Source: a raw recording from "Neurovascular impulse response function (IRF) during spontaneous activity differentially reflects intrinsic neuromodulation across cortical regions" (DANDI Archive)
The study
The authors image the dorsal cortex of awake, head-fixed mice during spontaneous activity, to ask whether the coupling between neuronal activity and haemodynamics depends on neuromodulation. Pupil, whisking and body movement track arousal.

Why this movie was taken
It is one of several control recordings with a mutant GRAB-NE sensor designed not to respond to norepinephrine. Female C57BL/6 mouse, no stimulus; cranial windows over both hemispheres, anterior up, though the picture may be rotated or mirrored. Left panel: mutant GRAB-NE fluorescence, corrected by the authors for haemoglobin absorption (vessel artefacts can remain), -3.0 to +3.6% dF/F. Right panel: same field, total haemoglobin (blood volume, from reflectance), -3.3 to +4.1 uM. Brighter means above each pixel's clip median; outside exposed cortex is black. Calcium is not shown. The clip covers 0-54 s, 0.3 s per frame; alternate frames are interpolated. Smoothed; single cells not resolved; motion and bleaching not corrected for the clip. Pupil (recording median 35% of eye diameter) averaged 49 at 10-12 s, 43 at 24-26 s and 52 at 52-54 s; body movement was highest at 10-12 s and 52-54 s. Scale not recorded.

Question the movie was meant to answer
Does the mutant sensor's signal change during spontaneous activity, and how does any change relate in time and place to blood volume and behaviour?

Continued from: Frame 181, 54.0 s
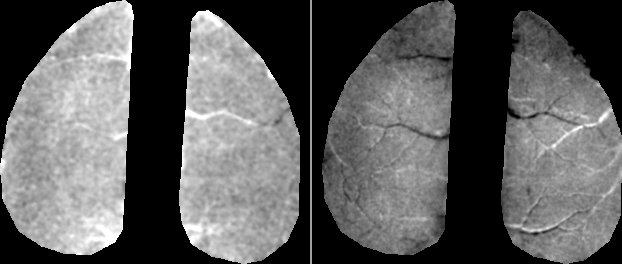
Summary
The cortex's pial arteries feed tissue that drains into veins running to the midline, and arterial smooth muscle sets regional blood volume. Here the cortex filled and emptied repeatedly, mostly every 3-4 s, in quiet as well as active periods. Arteries often led veins by up to about a second: refilling at 8.7-9.3 s spread inward from lateral feeding ends while veins were still emptying. Images are 0.6 s apart, so breathing or pulse could create some of the fastest swings, such as 45.6-46.2 s. Movement reorganised the blood. Around the bouts at 10-12, 22-24 and 46-48 s the midline veins emptied by about 3 uM, then matching medial-middle territories filled in both hemispheres (12.0, 24.0 and 48.0 s), probably by local dilation, while anterior cortex gained less or lost blood. During the final movement, lateral arteries engorged while midline veins stayed depleted.

The mutant sensor never stayed flat. Its tissue signal was about 1% above median at 11.4 s, 1.4% below at 36.0 s and 2% above at 53.4 s, while its veins flipped between dark and bright.

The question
Yes, the mutant sensor changes during spontaneous activity, and on two time scales. In 2 s averages its tissue signal rises and falls with the pupil across nearly the whole cortex (correlation 0.84 over 27 windows, and 0.77 without the final three). It averaged about 0.65% above median when the pupil was 40% or wider and 0.17% below otherwise. Body movement was a weaker predictor (0.40) and whole-field blood volume did not account for it. A second recording of this mouse agrees, largely through one final arousal, but two other mutant-sensor mice show no clear pupil link, so this is not yet general.

From image to image, the relation to blood depends on place: inverse in anterior and lateral tissue (correlation about -0.4 to -0.7), weakly positive over medial-middle territories and arteries. Equal fillings also gave different signals: near median at 31.2 s, deeply low at 36.0 s. Imperfect haemoglobin correction is likely, with oxygenation, movement or autofluorescence possible. In other mice, inert GFP and GRAB-NE gave similar widefield responses (PMC12119086). Without a working sensor in this animal, the movie cannot size the contamination.

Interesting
First, movement was followed by matched medial-middle filling in both hemispheres with early venous emptying. The excess of medial over anterior blood followed the pupil (0.73), and venous blood was lower when movement was higher (-0.61). Locomotion elsewhere dilates forelimb and hindlimb but not frontal cortex (PMC6893036) and empties draining veins early (PMC11931294). I am fairly confident of the pattern, less of its cause; calcium imaging and unilateral silencing would test it.

Second, sensor veins reversed sign without a matching change in venous haemoglobin: dark to bright at 36.0-36.6 s with veins still full, and a flash at 5.4 s with venous blood near median. Venous oxygenation may lag tissue inflow and escape correction. Confidence is low to moderate, because movement remains possible; separate oxy- and deoxyhaemoglobin maps, brief oxygen challenges and motion registration would help.

Third, the pupil-linked tissue rise, still present at 54.0 s after blood volume had returned, has the shape expected of norepinephrine. Flavoprotein autofluorescence or rising oxygenation could contribute, but confidence in either is low. The same imaging in mice without sensor, and in mice expressing an inert fluorophore, aligned to many arousals, would separate metabolism from optical error.

